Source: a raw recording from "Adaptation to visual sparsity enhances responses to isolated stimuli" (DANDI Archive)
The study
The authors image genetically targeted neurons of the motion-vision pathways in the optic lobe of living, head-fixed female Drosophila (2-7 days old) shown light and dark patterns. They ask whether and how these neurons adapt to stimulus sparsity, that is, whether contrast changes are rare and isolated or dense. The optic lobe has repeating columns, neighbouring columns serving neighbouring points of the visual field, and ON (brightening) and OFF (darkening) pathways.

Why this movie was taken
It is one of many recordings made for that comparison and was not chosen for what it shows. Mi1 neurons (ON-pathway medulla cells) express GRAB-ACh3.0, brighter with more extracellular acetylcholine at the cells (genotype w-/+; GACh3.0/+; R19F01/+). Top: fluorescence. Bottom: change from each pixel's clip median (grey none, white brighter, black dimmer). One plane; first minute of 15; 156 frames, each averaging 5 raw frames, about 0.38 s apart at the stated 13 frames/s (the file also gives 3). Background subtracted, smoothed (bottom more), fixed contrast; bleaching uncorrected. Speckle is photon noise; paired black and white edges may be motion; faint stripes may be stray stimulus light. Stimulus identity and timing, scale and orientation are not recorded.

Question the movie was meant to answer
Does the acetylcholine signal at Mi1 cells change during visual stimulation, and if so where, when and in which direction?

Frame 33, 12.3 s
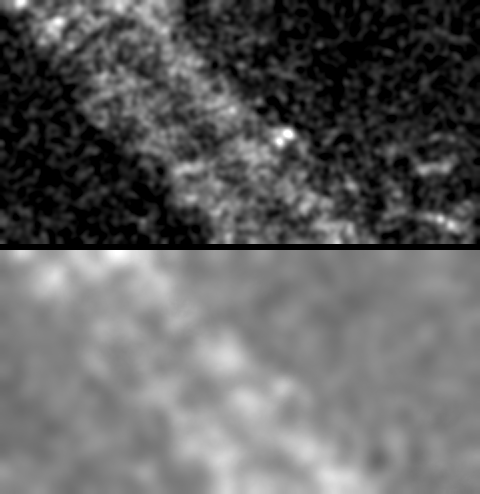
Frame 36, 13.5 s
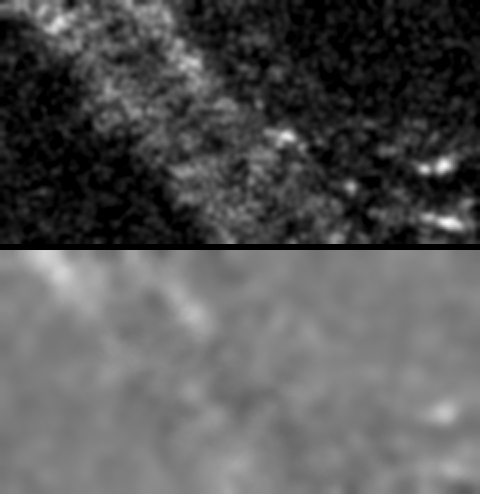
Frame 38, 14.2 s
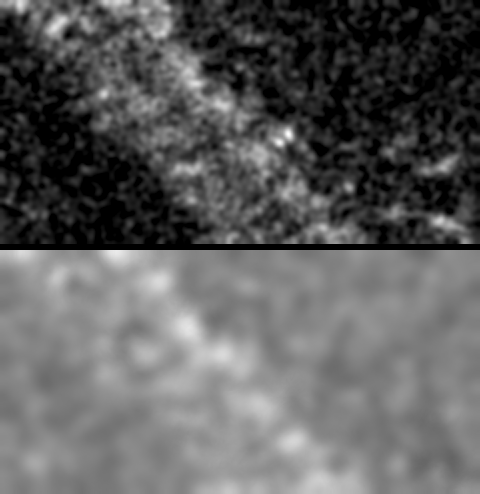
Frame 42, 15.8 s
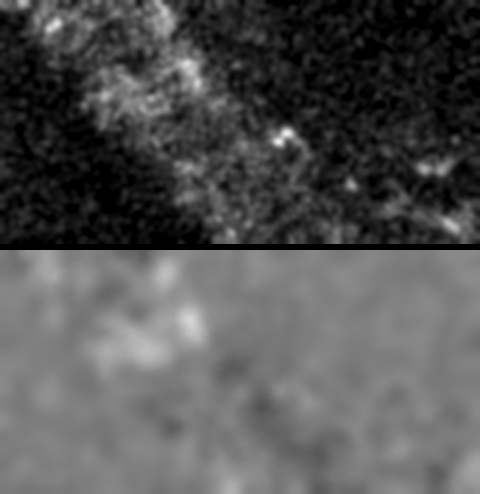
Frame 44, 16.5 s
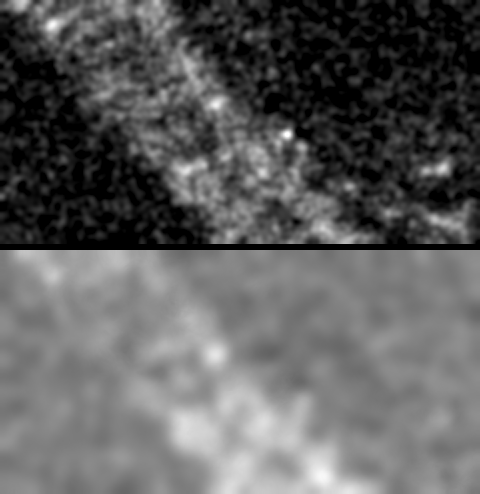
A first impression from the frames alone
A far-half column group raises acetylcholine in the dark phase of the flicker and stays up when the next light pulse is missing. Seen: the same small group is above median when background speckle is quiet, at about 9.6-10.0, 11.9, 13.8 and 15.8 s, each shortly before the next pulse. It is up again at 18.1-18.5 s, where an eighth pulse was due but none came. It then stays raised to about 21.2 s. Established: Mi1 is an ON cell, but medulla columns also contain cholinergic neurons driven by darkening, and the sensor reads any nearby source. Inference: one site may report a darkening-driven or dark-sustained source, giving opposite polarity to the rest of the band. A response to the omitted pulse, a steady local image, or spontaneous release would look similar. Caveats: the patch sits on a structurally bright spot, so motion changes it strongly, and a faint extra spot outside the band at 18.5 s hints at a small focus change.

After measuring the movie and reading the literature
Dark-phase acetylcholine in one fly column group
In one fly, a small column group kept a raised acetylcholine signal for about three seconds after a flicker ended, and part of it also brightened in the dark gaps of the flicker, but the main bright patch did not do so reliably and no flash was shown to be missing.

What could not be tested comes first: the stimulus log and the remaining 14 minutes are missing, so neither an omitted pulse nor a new stimulus after 17.3 s can be shown. The strict test also came out against the main patch: with frames that could overlap light onset excluded, it is brighter in late dark in only 3 of 6 cycles (t 0.44), and its brightest phase is early light.

Most of this Mi1 band gains acetylcholine in light, as expected for an ON cell: 35 of 67 regions prefer light and 7 prefer late dark. Stray light gives seven pulses of about 1.1 s every 2.01 s, ending at 17.28 s. The named patch is indeed high at 9.6-10.0, 11.5-11.9, 13.8 and 15.8 s and is modulated at the flicker period, leading the lower band by about 0.45 s with or without registration. Its partner across the band is the better evidence: higher in late dark in 5 of 6 cycles under the strict window (t 3.5). Both exceed all sham trains under the looser window, chosen after seeing the data. The pattern is not opposite polarity; it is recovery in darkness, a peak near light onset and decline in light. Two of four other flies show such regions, two show none, and one of the positive flies moves with the light.

The later rise is clearer. From 17.5 to 19.7 s the patch is 144 units, against 104 before the flicker, and its excess over the band beats every later window. Neurites that brighten with focal shifts were low then, though they flash at 20-20.4 s. All five movies share the seven-pulse block and later events, often sweeping along the band, so a change of stimulus is my preferred inference. It is weakened because no other fly has an exceptional local rise at that time (0 of 4) and stray light does not change.

Averaging five raw frames (0.38 s) can smear an onset response into the preceding dark frame, which matters most for the patch. The one-minute excerpt gives only seven cycles and one flicker end. One plane cannot exclude focus changes, and display smoothing blurs neighbouring columns. None of these easily makes the partner's rise or a three-second local elevation.

Mechanism is untested: an OFF cholinergic cell, surround suppression or Mi1's own release (Mi1 is cholinergic). OFF glutamate at Mi1 is known, and the source abstract already reports light and dark responses in ON-pathway neurons.

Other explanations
- Omitted pulse or sustained dark response, about 20%. For: P is up from before 18.2 s and stays up with no stray light. Against: no equal rise in darkness at 2.6-3.9 s; the train stops after 7 pulses in all 5 movies, and only one such end is seen per movie, so omission cannot be separated from the end of a block.
- Early ON response smeared by 5-frame averaging: can explain much of P's lead (one frame is 0.38 s; strict window t 0.44); not Q, nor rises seen a full second before onset.
- Focus or lateral motion: about 15% for the dark-phase rise, 10% for 17.7-19.6 s. For: r 0.69 with neurites after 21 s; light-locked landmark movement in rec_16123686. Against: registration changes little; neurites low while P is high. Focus itself cannot be corrected in one plane.
- Surround suppression by neighbouring columns, against a local OFF cholinergic source: cannot be told apart here.
- Spontaneous release, about 10% for the post-flicker rise.

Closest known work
- Nearest: source abstract (record; opened; no PMC id found). Same: ON-pathway cells can respond to dark as well as light. Left as new: only that the mixture may differ between columns of one field and between flies.
- PMC6823504 (passages opened). Same driver line, R19F01; glutamate at Mi1 dendrites is OFF, consistent with L1. Differs: glutamate, white noise, no column comparison.
- PMC8371135 (passages opened). Response sign depends on receptive-field position in CT1 and Tm9. Differs: OFF-pathway cells, calcium.
- PMC5435463 (passages opened). Mi1 and Tm3 are putatively cholinergic, so the sensor may read Mi1's own release. Anatomy only.

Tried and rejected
- Strict dark window: removes the effect for P, keeps it for Q.
- Wide dark window: P t -0.2, Q t 3.4.
- Sham trains and later-window nulls: support P, Q and the post-flicker rise in this movie, but not a post-flicker rise in the other four.
- Registration: little change; a first attempt failed on a library argument.
- A top region was tested as another dark site: it is frequency-doubled (F2 15, F1 1-2), so it responds to both transitions with no late-dark preference.
- Stray light after 17 s: does not identify the next stimulus.

